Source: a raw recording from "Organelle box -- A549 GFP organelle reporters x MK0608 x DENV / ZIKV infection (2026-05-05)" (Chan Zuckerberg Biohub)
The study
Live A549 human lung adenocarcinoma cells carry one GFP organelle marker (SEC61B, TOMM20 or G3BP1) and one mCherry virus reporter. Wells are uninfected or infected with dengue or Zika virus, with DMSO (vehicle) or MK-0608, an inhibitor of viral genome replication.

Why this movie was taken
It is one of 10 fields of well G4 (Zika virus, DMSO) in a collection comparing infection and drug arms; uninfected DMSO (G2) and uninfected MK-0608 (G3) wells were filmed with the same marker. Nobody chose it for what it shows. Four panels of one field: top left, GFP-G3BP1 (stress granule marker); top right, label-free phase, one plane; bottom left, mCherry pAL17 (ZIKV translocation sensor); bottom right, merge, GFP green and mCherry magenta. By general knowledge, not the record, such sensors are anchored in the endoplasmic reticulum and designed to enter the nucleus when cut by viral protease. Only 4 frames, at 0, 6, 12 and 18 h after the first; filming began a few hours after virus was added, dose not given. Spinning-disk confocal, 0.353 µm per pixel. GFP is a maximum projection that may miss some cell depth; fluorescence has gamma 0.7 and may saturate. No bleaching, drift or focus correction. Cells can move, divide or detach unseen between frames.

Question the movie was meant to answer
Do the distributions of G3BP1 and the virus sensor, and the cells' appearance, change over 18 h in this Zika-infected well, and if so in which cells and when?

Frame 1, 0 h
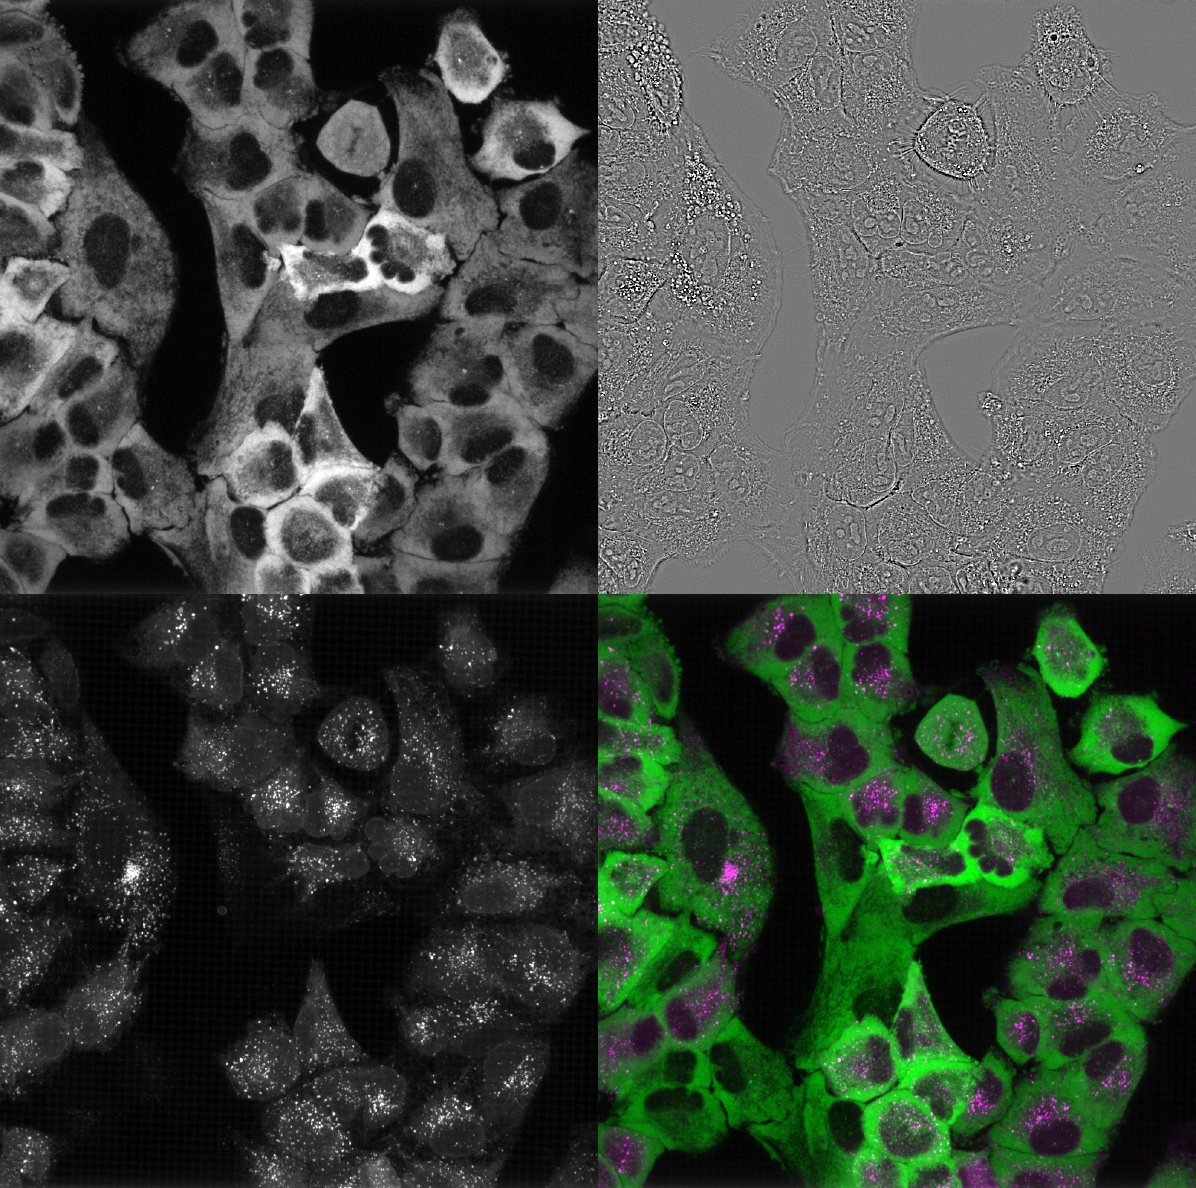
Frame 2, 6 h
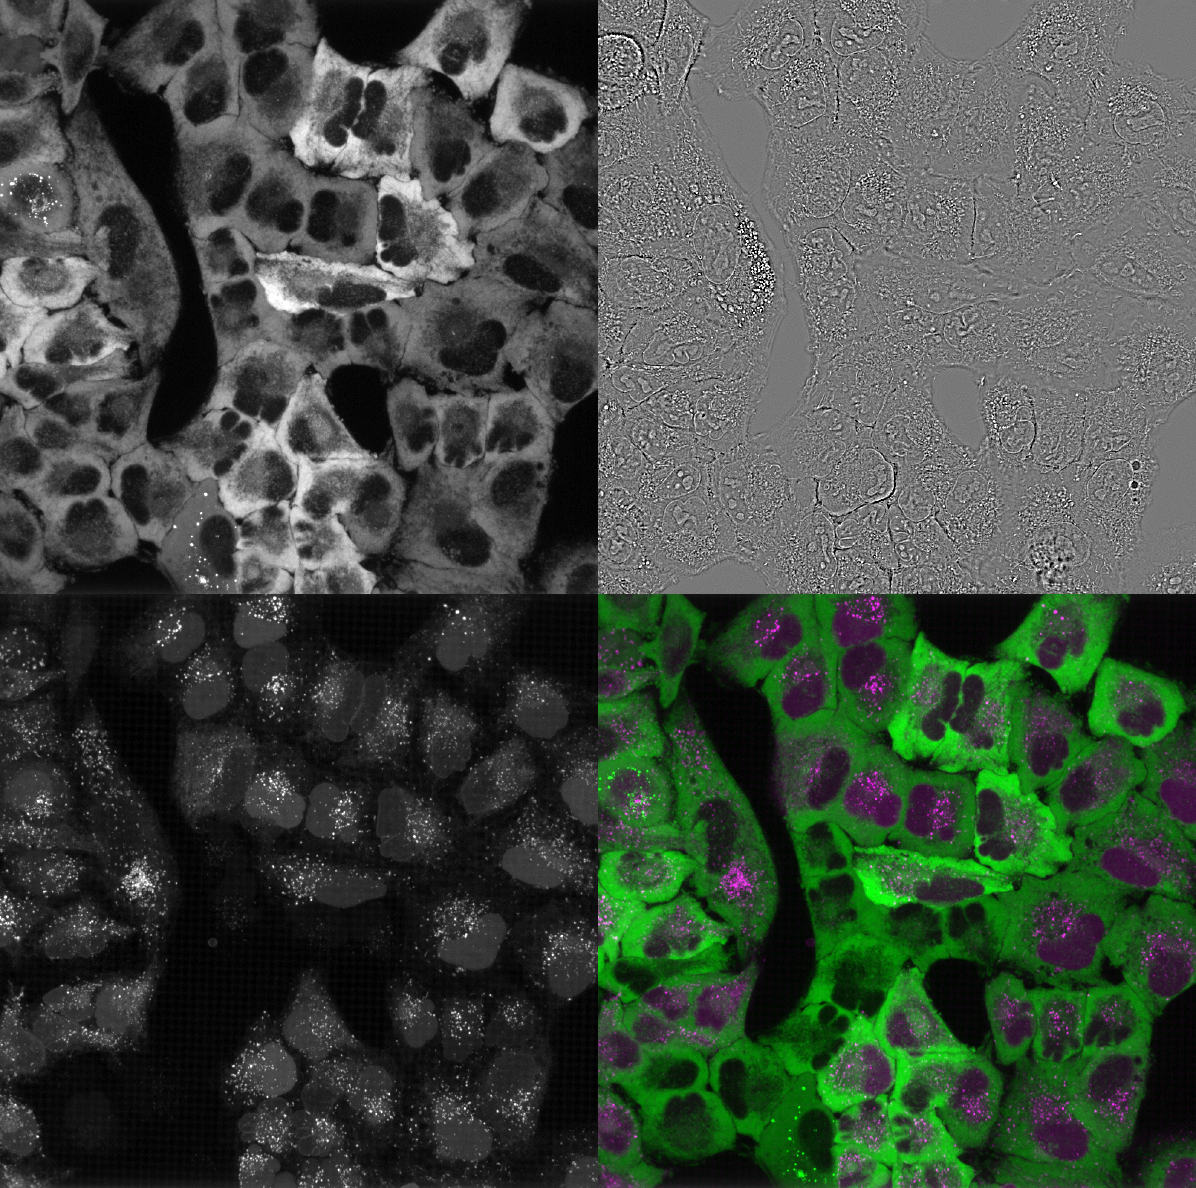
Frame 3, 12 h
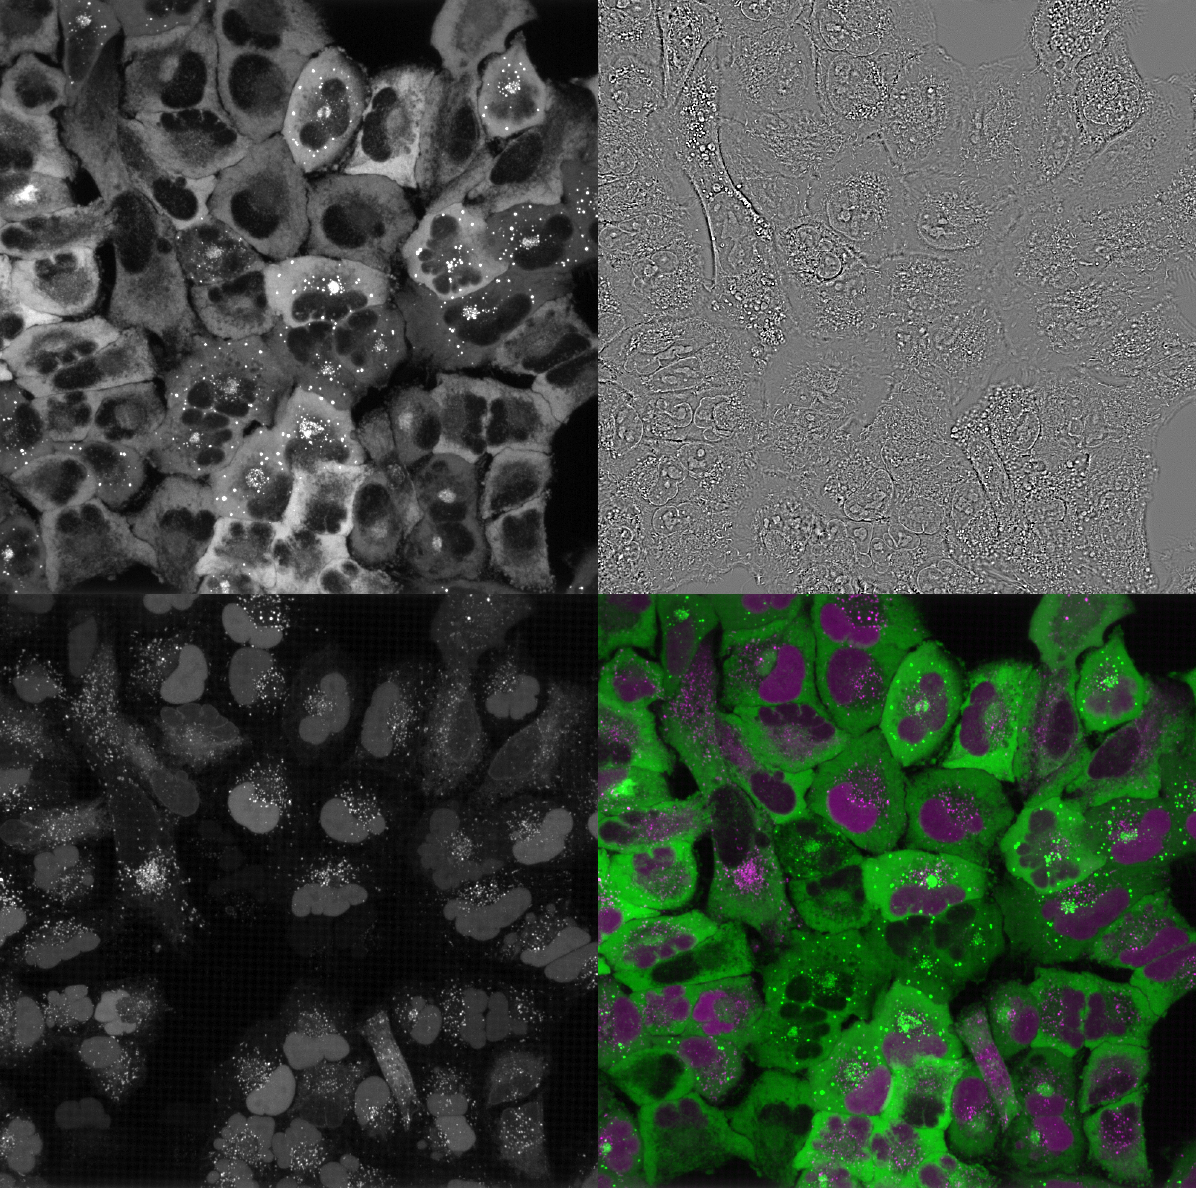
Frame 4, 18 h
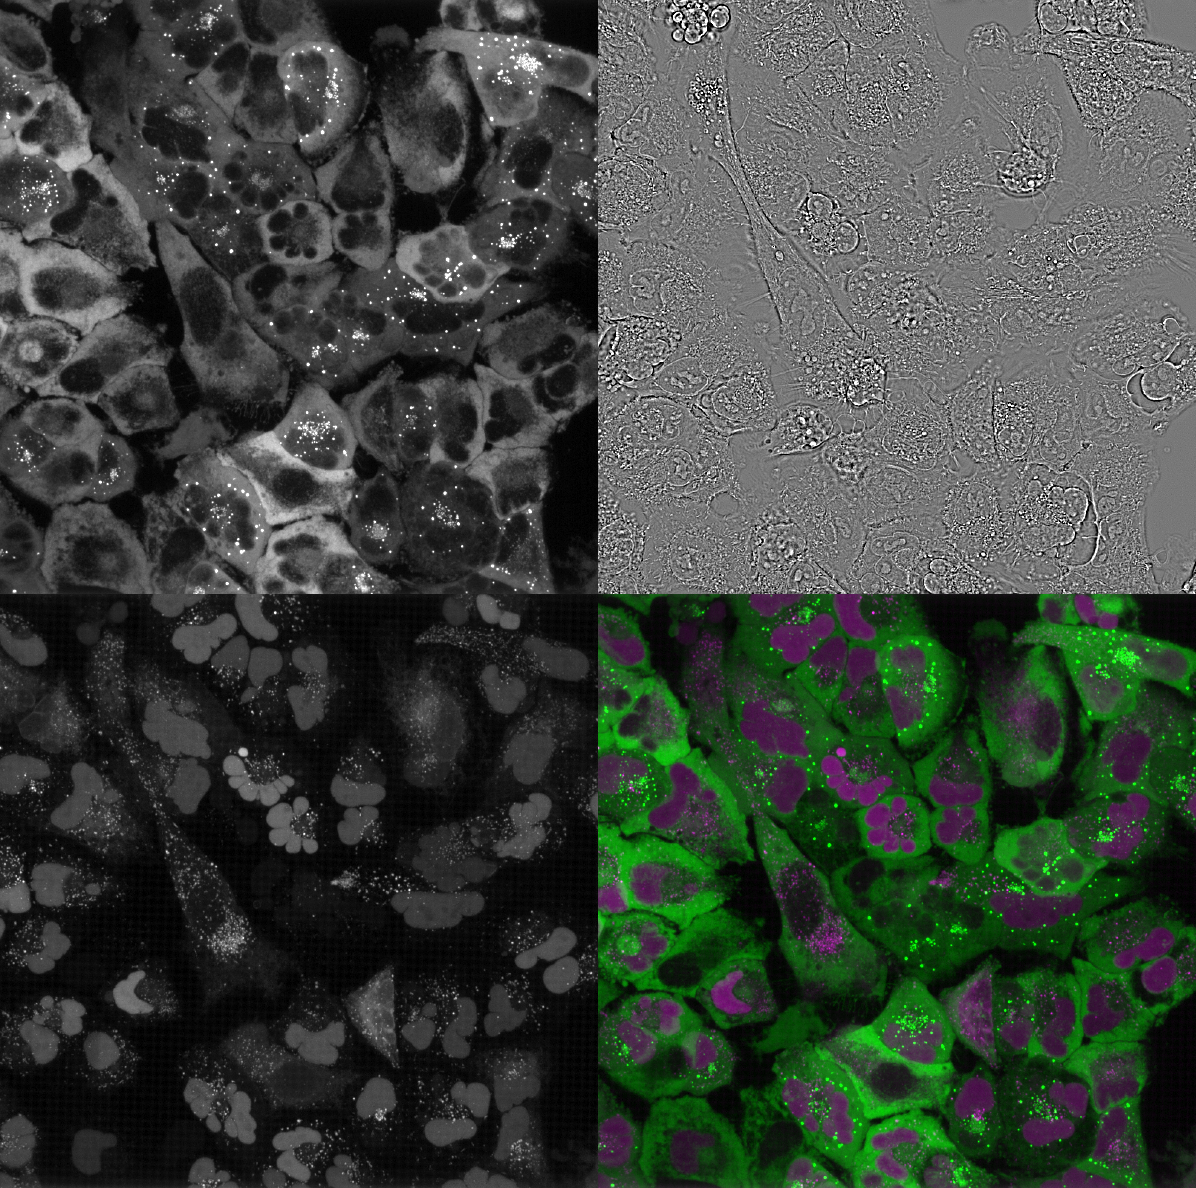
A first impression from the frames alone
A smooth compact G3BP1 patch, ring-like in one cell, occupies the nuclear hollow and differs from round granules. Frames: in a few cells G3BP1 forms a single soft-edged patch in the nuclear indentation with few or no scattered foci. In the oval foci-bearing cell near the top at 12 h it looks like a small ring. Established knowledge: Zika remodels perinuclear ER into a dense compartment, and G3BP1 has been copurified with Zika replication complexes. Inference: the patch could be G3BP1 on or around that compartment, perhaps a stage before or separate from stress granules. In a maximum projection it may instead be thick cytoplasm in a nuclear fold.

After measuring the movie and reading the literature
Stress-granule protein forms a patch beside the nucleus
In one Zika-infected well a stress-granule protein often gathered in a single patch or ring beside the nucleus (42 of 147 image crops at 12-18 h, against 1 of 273 from uninfected wells), and at 5 of 14 patch sites followed for six hours granules later filled the same spot.

What decides the mechanism could not be tested: these movies hold no viral, ER or translation marker, no soluble GFP, no z-stack, and no Zika well with MK-0608. What follows is an observation with an inferred cause.

G3BP1 is normally spread through the cytoplasm and condenses into stress granules when translation stops. In this Zika well many cells also show a single patch, sometimes a ring, in the hollow beside a lobed nucleus. In shuffled, unlabelled crops I scored 42 of 147 as patches at 12-18 h in three Zika fields, 7 of 186 at 0-6 h, and 1 of 273 in three uninfected movies. This is one reader with imperfect blinding, crops are not cells, all Zika fields share one well, and three automatic detectors alone failed to separate the groups.

The maximum projection could have made some patches: 10 of 42 are no brighter than nearby cytoplasm. The other 32 are brighter, and equally lobed control nuclei lack them, so projection is unlikely to explain all. Saturation can make bright bodies look smoother than they are, in at least two cases.

I followed 14 patch sites by position for six hours. Five became granular clusters in place (two share one cluster), one became a compact textured body, one a saturated body, the mixed ring cell hardly changed, and six stayed smooth. Three of the five converting sites were already slightly textured at 12 h. Only 5 crops were patches at 6 h although dozens of granular peaks were present at 12 h, and one cell may have gone the other way. A regular patch-before-granule sequence is thus not shown.

The likeliest explanation, about even odds, is G3BP1 on or around the perinuclear Zika replication compartment. Nuclear reporter is raised near 37 of 42 patches, but patch-free neighbours were not compared. G3BP1 overlaps dsRNA in fixed Zika-infected Huh7 cells (PMC6613768), and other RNA-binding proteins enter the compartment (PMC5531678; PMC11578589). Against it, G3BP1 was not enriched at Zika replication organelles in A549 RNase L-knockout cells (PMC10830107), and these patches look smaller than published main compartments (PMC10754076). Early, unresolved granules at the cell centre are the strongest rival.

The record has no paper. Recruitment itself is known; the live view of granules filling the patch site is what I did not find, with one relevant A549 paper unreadable. Imaging every few minutes, with dsRNA or NS3, PABP and an ER marker, and a Zika plus MK-0608 well, would decide.

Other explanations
1. Unresolved or early stress granules clustered at the cell centre, without viral RNA: about 35%. For: 3 of 5 converting sites already textured at 12 h; saturation may hide texture. Against: 6 of 14 sites stayed smooth over 6 h, some as rings.
2. Thick cytoplasm in a nuclear fold, shown by the maximum projection: about 10% overall; plausible for the 10 of 42 crops no brighter than cytoplasm. Against for the rest: contrast above nearby cytoplasm, and equally lobed control nuclei lack patches (1/273). No z-stack or soluble GFP to settle it.
3. Reverse or oscillating order: not excluded. Main 25,195 seems to go foci (6 h), compact bright mass (12 h), foci (18 h), identity uncertain.
4. Bleed-through: unlikely. Reporter puncta fill the same hollow in uninfected wells with no patch.
5. A well effect unrelated to virus: cannot be excluded with one Zika well.

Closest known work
Nearest, opened: PMC6613768. Fixed Huh7, Zika, one day: G3BP1 strongly colocalises with dsRNA and cofractionates with replication complexes. Same: infection relocates G3BP1. Left as new: live view of the patch or ring and of granules filling the same site at 5 of 14 sites.
PMC10830107 (opened): A549 RNase L-KO, Zika 24 h; 10% of infected cells have canonical granules depleted of viral RNA, and G3BP1 is not enriched in replication organelles. Conflicts with the replication-site reading.
PMC5531678 (opened): TIAR concentrates at perinuclear Zika RNA; cites Japanese encephalitis virus capsid-Caprin-1 holding G3BP1 and USP10 perinuclearly (original not opened).
PMC10754076 (opened): live ER clustering into perinuclear compartments; no G3BP passage returned.
PMC11578589 (opened): IGF2BP1/2/3 and YBX1 move to the perinuclear cage-like Zika compartment; fixed.
PMC11962251, PMC12472450 (reviews, passages opened): G3BP1 recruitment and live granule oscillation in hepatitis C; no such Zika sequence in the passages read.
PMC5533921 (Hou 2017): not in the open collection, unchecked. PMC12282152: abstract only; an arterivirus recruits G3BP1 to replication sites.

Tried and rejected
Three automatic detectors alone did not separate smooth patches in infected from control movies; they mostly returned edges and folds. The separation therefore rests on one reader's visual scoring of shuffled crops.
My earlier statement that soft patches lie below saturation was wrong for at least two bodies (main 25,195; other4 527,30). Counting the mixed ring cell as a conversion is withdrawn (15 to 18 foci).
A regular patch-then-granule sequence is not supported by counts: only 5 patch crops at 6 h in three fields, yet dozens of granular peaks at 12 h (27, 29 and 27 at threshold 1.3), so most granules appeared without a patch sampled before them. A patch stage shorter than 6 h could explain this but is untested.
Bleed-through rejected. Phase: no distinct structure at the patches.

